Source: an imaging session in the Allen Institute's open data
# A resting mouse, a motionless grating, and inhibition that beats four times a second

Nothing on the screen moved or flickered at four cycles per second. Yet whenever this mouse settled in front of a stationary grating, the inhibitory network of its primary visual cortex broke into a 3.8 Hz beat. The beat came in bursts of about five cycles, returned every three seconds or so, and filled more than a third of the animal's resting time. It vanished during running and never appeared in the short periods with a blank screen.

At least three quarters of the inhibitory cells followed the beat, but only about a quarter became more active while it lasted. A larger number became less active. Within a second, the circuit shifted activity from one set of inhibitory cells to another and broke it into pulses. This document describes that exchange, how movement and vision steer it, and what the cells go on signalling about the stimulus meanwhile.

## The circuit and the experiment

Cortical inhibition is divided among several families of interneurons. Parvalbumin basket cells inhibit the cell bodies of excitatory neurons and control when they fire. Somatostatin cells mostly inhibit dendrites. VIP cells mostly inhibit other interneurons, and neurogliaform cells, common near the surface, supply slow, diffuse inhibition. Here all families were targeted with the same fast calcium indicator, jGCaMP8s, so any family name attached to a cell below is a guess. Excitatory cells were not recorded, so inhibition itself is inferred.

The recording covers 551 interneurons in a six-month-old male mouse, after removal of 45 apparent duplicates. They lay in eight planes, 40 to 320 µm deep, beneath one patch of cortex 400 µm wide. This spans layer 1 and most of layers 2/3. The mesh of labelled axons and dendrites between the cell bodies, the neuropil, gives a pooled reading of the inhibitory network. Each plane was sampled 9.5 times a second, but the planes were visited in a staggered order, so their common signal can be followed four times faster.

The session was the first stage of training on a change-detection task. For 15 minutes a grating stayed on the screen and turned through a right angle every 6 to 12 seconds, typically 7.5. It was nominally horizontal or vertical. Each of the 118 turns was followed 0.13 s later by a free drop of reward. No licks were registered, so nothing shows that the mouse drank or learned. It rested for 64% of the time and ran for 22%, typically at about 60 cm/s. No pupil or eye measurements were available.

"Activity" below means fluorescence in percent above a cell's baseline. Some changes are given in units of the cell's own standard deviation (SD).

## 1. The resting network beats in short, recurring bursts

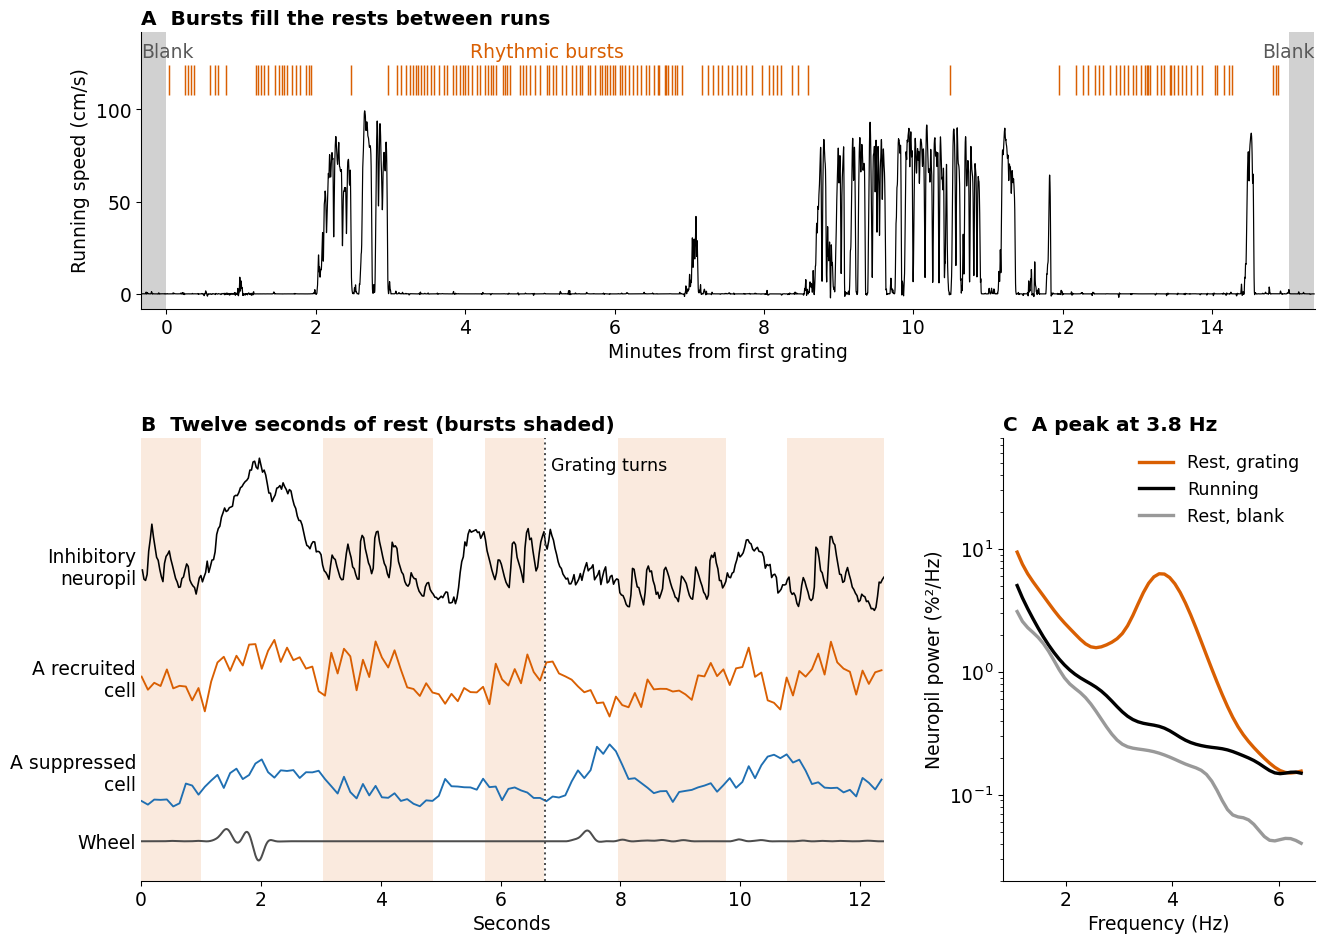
The network produced 164 bursts, meaning short trains of population pulses (panels A and B). A typical burst lasted 1.2 s and began 3.2 s after the start of the one before. Bursts occupied 38% of resting time, or 33–45% under stricter or looser definitions, against 0.4% of running time. Power between 3 and 5 Hz was ten times greater at rest than in running (panel C).

Each pulse rose in about 80 ms and decayed over about 180 ms, the shape expected from a brief volley of spikes followed by a pause. Pulses reached opposite sides of the patch within a few milliseconds of each other. They were largest in the deepest planes, where the neuropil signal swung by about 14%, compared with 7% at 120 µm.

The cell bodies took part. Of the 551 cells, 93% followed the beat in phase more closely than chance allows, and 77% still did so when the surrounding neuropil signal was subtracted in full. Brain movement from breathing or heartbeat is a poor explanation. The pulses brightened nearly all cells together, whereas a shift of focus should brighten some and dim others. They were absent when the mouse ran, and a visual event could set their timing.

The grating seems to promote the rhythm. No burst occurred in 38 s of blank screen before and after the task, although the mouse was not running and fidgeted no more than usual. Every 19 s stretch of grating without running contained some bursting, and the first burst came 2.5 s after the first grating appeared. However, the blank periods were short and lay at the ends of the session, when arousal may have differed. In the last one, mean activity jumped from 23% to 54%, as high as in running.

Other work has identified a 3–6 Hz rhythm in the visual cortex of awake, immobile mice. It is strongest in layer 4 and has been proposed as a counterpart of the primate alpha rhythm (Senzai and colleagues, 2019, PMC6367010). A voltage-imaging study found about 1.5 spontaneous bouts per minute with a blank screen (PMC12894671). This mouse produced 11 per minute with a grating, though the methods differ. The rhythm has been tied to the loop between thalamus and cortex, but that origin is disputed. A plausible reading is that steady visual input drives such a loop, which oscillates whenever arousal falls far enough.

## 2. A burst changes which cells supply the inhibition

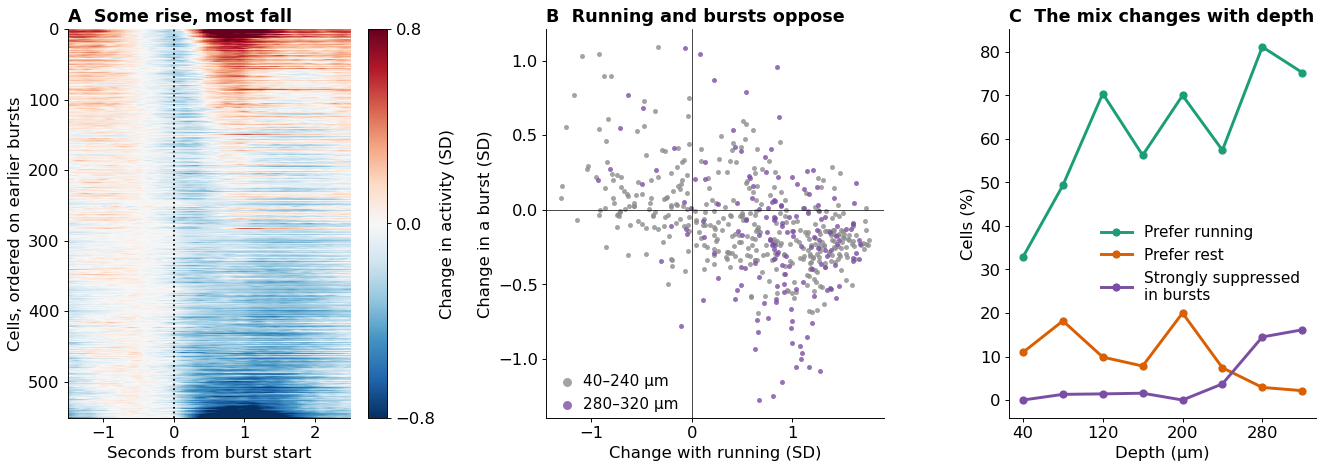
Following the beat and gaining activity from it are different things. Compared with the moment before a burst, 309 cells (56%) became less active during it and 122 (22%) became more active (panel A). Each cell kept its role: responses to the earlier bursts predicted responses to the later ones with a correlation of 0.95. The split survived with no neuropil correction at all, with 332 cells falling and 85 rising.

Much of the overall fall was the aftermath of movement. Half the bursts came within three seconds of a movement, and across these mean activity dropped by 8 percentage points. Across the others it dropped by only 1.5, with 40% of cells falling and 27% rising, in the same pattern as before. Well away from movement, mean activity was almost equal in bursts and in the gaps between them, 17% against 18%. A burst thus mainly redistributes activity.

Running pushed the cells roughly the other way. It raised activity by more than half an SD in 340 cells (62%) and lowered it by as much in 52 (9%). These preferences agreed between the two halves of the session, with a correlation of 0.87. The more a cell gained from running, the more it tended to lose in a burst (rank correlation −0.45; panel B). This held in all eight planes, and without preceding movement. The opposition was incomplete, since about a third of the cells recruited by bursts also preferred running.

Bugeon and colleagues (2022, PMC9279161) identified interneurons by their gene expression after imaging them. Putative basket cells were most active in oscillatory rest. Most VIP cells, and the putative Martinotti type of somatostatin cell, were most active in running, and the ordering tracked the cells' acetylcholine receptors. Their microscope was too slow to establish the frequency of the oscillation. The present session shows a similar ordering at work within single one-second bursts. If the same identities apply, each burst briefly shifts inhibition from the dendrites of excitatory cells towards their cell bodies. Other families probably join in, because bursts also recruited a fifth of the cells in layer 1, which lacks parvalbumin cell bodies.

## 3. Depth sets the mix, but neighbours need not agree

The share of cells preferring running rose unevenly from 33% at 40 µm to 75–81% at 280–320 µm (panel C above). Cells preferring rest made up 8–20% of each plane down to 200 µm and only 4% of the bottom three.

Most cells lay along a continuum, but one deep group stood out. Thirty cells fell by more than 0.6 SD in bursts, and 25 of them lay at 280–320 µm. They formed 15% of the cells there and 1% of those above. They were active in running and in the gaps between bursts. Even while suppressed, they followed the beat as closely as the typical cell, but they came late in each cycle. They trailed the most strongly recruited cells by about 30 ms, or 8 ms with no neuropil signal removed and 43 ms with all of it removed. Somatostatin cells are a reasonable guess. The excitatory synapses onto them are known to strengthen during sustained firing, so short volleys should recruit them late and poorly. Slower calcium handling could also produce the lag.

A different set barely followed the beat. Such cells made up 36% of the population at 120–200 µm, against 7% deeper down. Three quarters of all weak followers preferred running, against 62% of all cells. Their depth and behaviour would suit VIP cells.

Sideways distance mattered little. Two cells in one plane had an average activity correlation of 0.34 when 15–50 µm apart and 0.30 when more than 300 µm apart. Across the full 280 µm of depth it fell to 0.22. A cell's response to bursts said nothing about that of its nearest neighbour (correlation 0.00). Two shared patterns accounted for about half of all the variation in activity: a common rise and fall (36%), and a seesaw between running and resting cells (16%). The likely arrangement is a few widely broadcast inputs, read differently by intermingled cell types.

## 4. A twitch breaks the rhythm for a second, a run for much longer

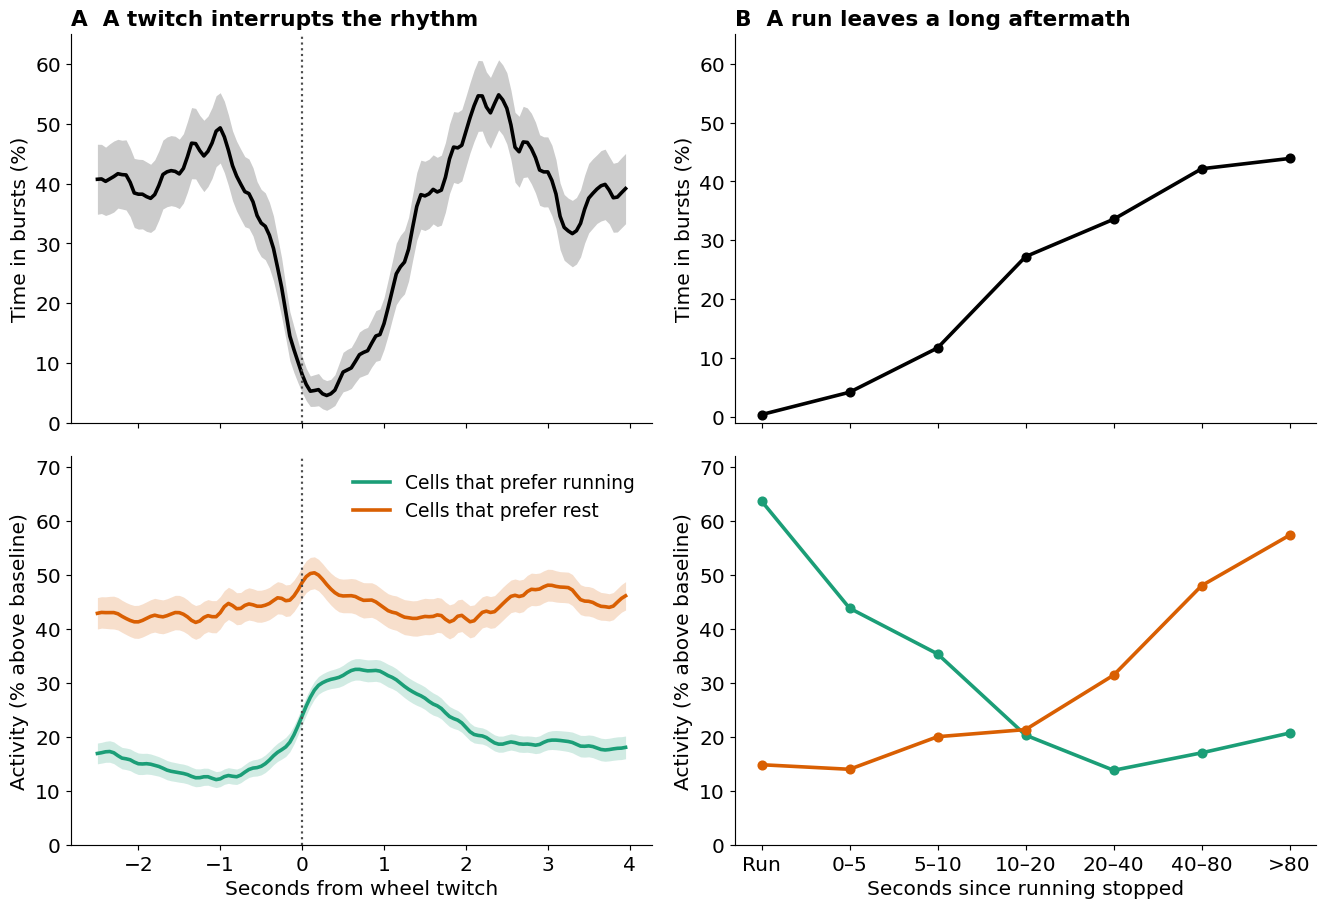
The resting mouse made 68 isolated twitches, each moving the wheel by about 5 mm. Around these, time spent in bursts collapsed from 43% to 6%, then recovered within two seconds (panel A). Activity rose in 81% of the cells. The average rise was 15 percentage points, about half the 28 points that separated full running from rest. So small a movement is unlikely to produce this through effort alone. More probably a brief surge of arousal both moves the animal and switches the cortex.

Real running left a long aftermath (panel B). Bursts filled only 4% of the first five seconds after a run, 27% of the period 10–20 s after it, and 42% after 40–80 s. The cells that preferred running had subsided by 10–20 s. Those that preferred rest recovered far more slowly. Their activity was 15% during running, still only 21% after 10–20 s, 48% after 40–80 s, and 57% beyond that. For a while after a run, neither group was very active.

The cells that preferred rest were not suppressed by twitches. They therefore seem to track how long the mouse has been calm more than whether it is moving. One guess is that two processes overlap: a fast drive that accompanies any movement, and a neuromodulatory tone that takes a minute to clear after a run. The slow recovery appeared after both long running episodes, but two episodes are few, and a slow shift of focus cannot be fully excluded.

## 5. A turning grating makes the resting circuit ring

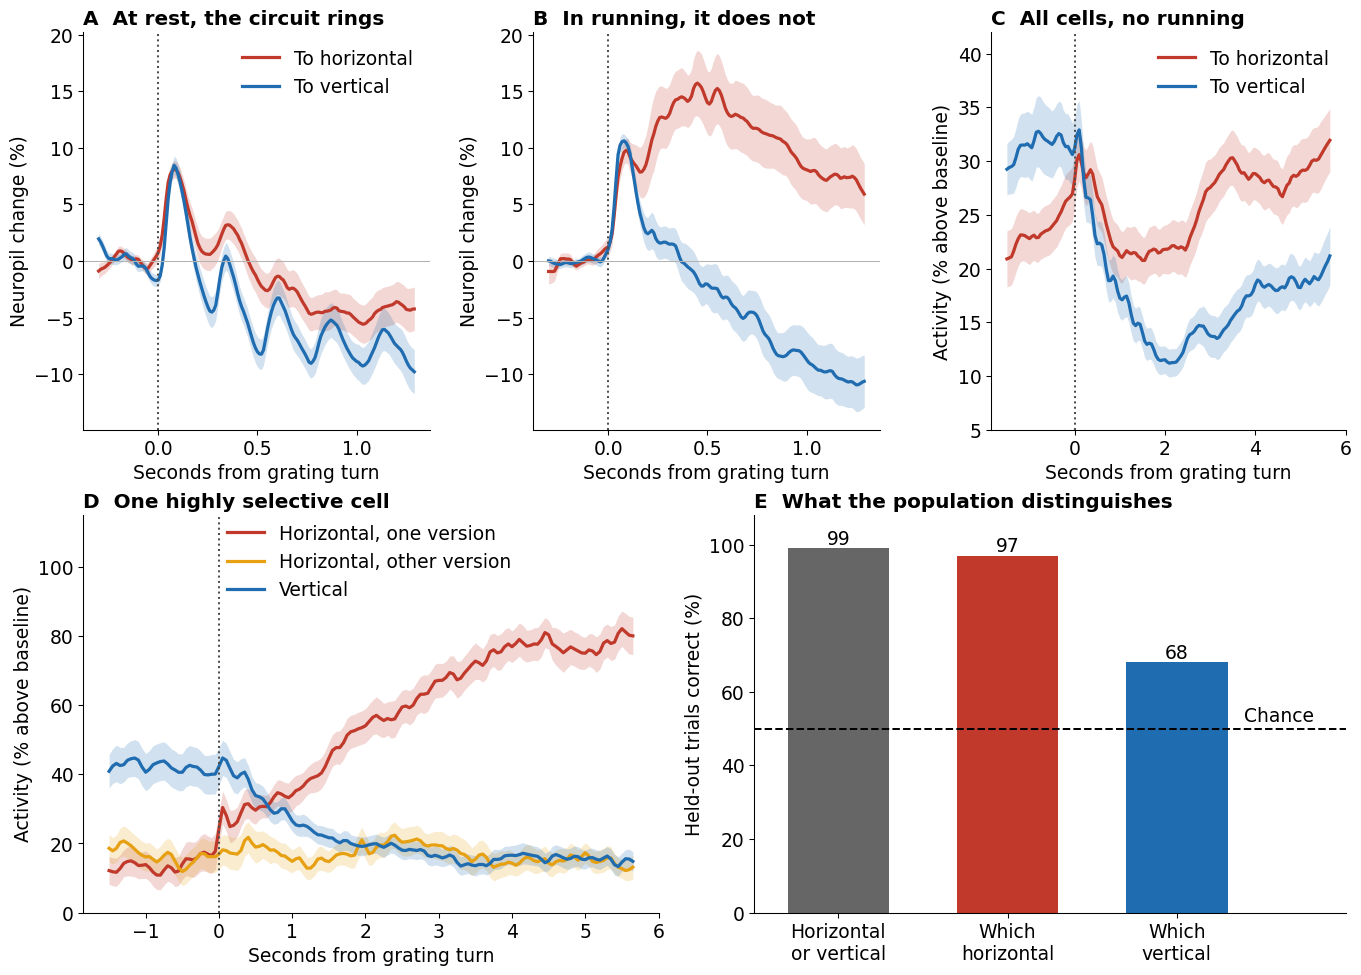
Each turn drove a sharp pulse through the inhibitory neuropil, peaking within about 0.1 s. This was too early to be caused by the reward. At rest, echoes followed at 0.34, 0.60 and 0.87 s, the spacing of the spontaneous rhythm, and they lasted longest after turns to vertical (panel A). During running the same first pulse had no clear echoes (panel B). After turns to horizontal it gave way to a plateau about 13% above the starting level. After turns to vertical, when the mouse also tended to slow down, it simply decayed. The animal's state thus governed the ringing, while a plateau also needed the horizontal grating.

On trials without running, time in bursts rose from 27% before a turn to 52% one to two seconds after it. Still, the turns did not account for most of the rhythm, as two thirds of bursts began more than two seconds after the latest turn. The 26 turns that landed in an ongoing oscillation did not clearly reset it. This fits a circuit that oscillates by itself and can be nudged into starting.

Only 168 cells (30%) were reliably excited in the first quarter second, including 43% of those at 240–320 µm and 21% of those at 40–160 µm. That gradient would fit input arriving from layer 4. These cells rose by 14 percentage points during running and by 7 otherwise. The first ten turns of the session drew a rise of 19 points without sustained running. Either the stimulus lost its novelty quickly or the mouse calmed down.

## 6. After the pulse, interneuron activity dips and slowly climbs

A new stimulus paired with reward might be expected to excite interneurons for seconds. Here the brief pulse was followed by a trough. Averaged over all turns, activity fell from 35% before the turn to 25% about two seconds later. In that interval 351 cells (64%) were reliably less active and only 11 were more active.

That average joins two unequal cases. Turns to vertical, the weaker stimulus, lowered activity by 20 points. Turns to horizontal lowered it by only 1, with about a quarter of cells rising and a fifth falling, so here the dip merely cancelled the expected rise. Trials without running showed the same contrast (panel C). After both kinds of turn, activity then climbed by about six points between the trough and the fifth second, although the image did not change.

When running, the mouse often slowed after a turn, on average from 68 to 38 cm/s, and mainly after turns to vertical. But slowing does not explain the trough, which was just as deep on 31 trials with a motionless wheel. Bursts may explain part of it, but the same dip and climb appeared in the resting gaps between them.

The climb towards the next turn could be read as anticipation of reward. But the trough did not steadily deepen over the session, and there was no recorded licking to suggest expectation. Recovery from suppression is the simpler account. Perhaps a fresh full-field pattern briefly damps the local excitatory cells, and the interneurons lose their drive. Because every turn came with a reward delivery, the two cannot be separated as causes of this slow response.

## 7. The cells keep reporting the grating through it all

Interneurons are often described as weakly tuned, yet together these cells identified the grating as horizontal or vertical on 99% of held-out trials (panel E). The signal persisted for as long as it could be tested, beyond five seconds. Single moments of activity gave 98% accuracy during bursts, 98% between them and over 99% in running. The rhythm therefore did not erase the stimulus, although calcium signals are slow enough to bridge brief lapses.

The preference was lopsided. With running and slow drift allowed for, 288 cells preferred horizontal and 24 preferred vertical. Much of this was a shared rise in the whole population, as expected if interneurons pool from excitatory neighbours that have a common bias.

More surprisingly, the cells separated two gratings of the same orientation. The horizontal grating appeared in two versions, half a turn apart, which presumably differ only in where the light and dark bars fall. The population told them apart on 97% of trials, and 176 individual cells did so. One of the most selective built up its response over four seconds to one version and ignored the other (panel D). The two vertical versions were distinguished on only 68% of trials, and by just two individual cells.

These interneurons thus appear to carry a lasting signal about local light and dark, as well as orientation. Why mainly for horizontal bars is unknown. Mice move their eyes mostly sideways, which would scramble the position of vertical bars on the retina and leave horizontal bars in place. Alternatively, the vertical bars may happen to fall symmetrically on the part of the visual field that this patch serves.

## What this session adds

In this one mouse, rest was an alternation every few seconds between unpulsed and pulsed interneuron activity, with different cells coming to the fore in each. Twitches, runs and turning gratings each shifted that balance on their own time scale, while the identity of the grating stayed readable throughout.

Rhythms near this frequency are known to grow as stimuli become familiar (PMC8018737). Here one burst came before the first rewarded turn, so the rhythm did not need this session's rewards, though earlier experience of gratings is unknown. Whether it changes as the animal learns, and whether the recruited and suppressed cells really include basket and somatostatin cells, remain open.

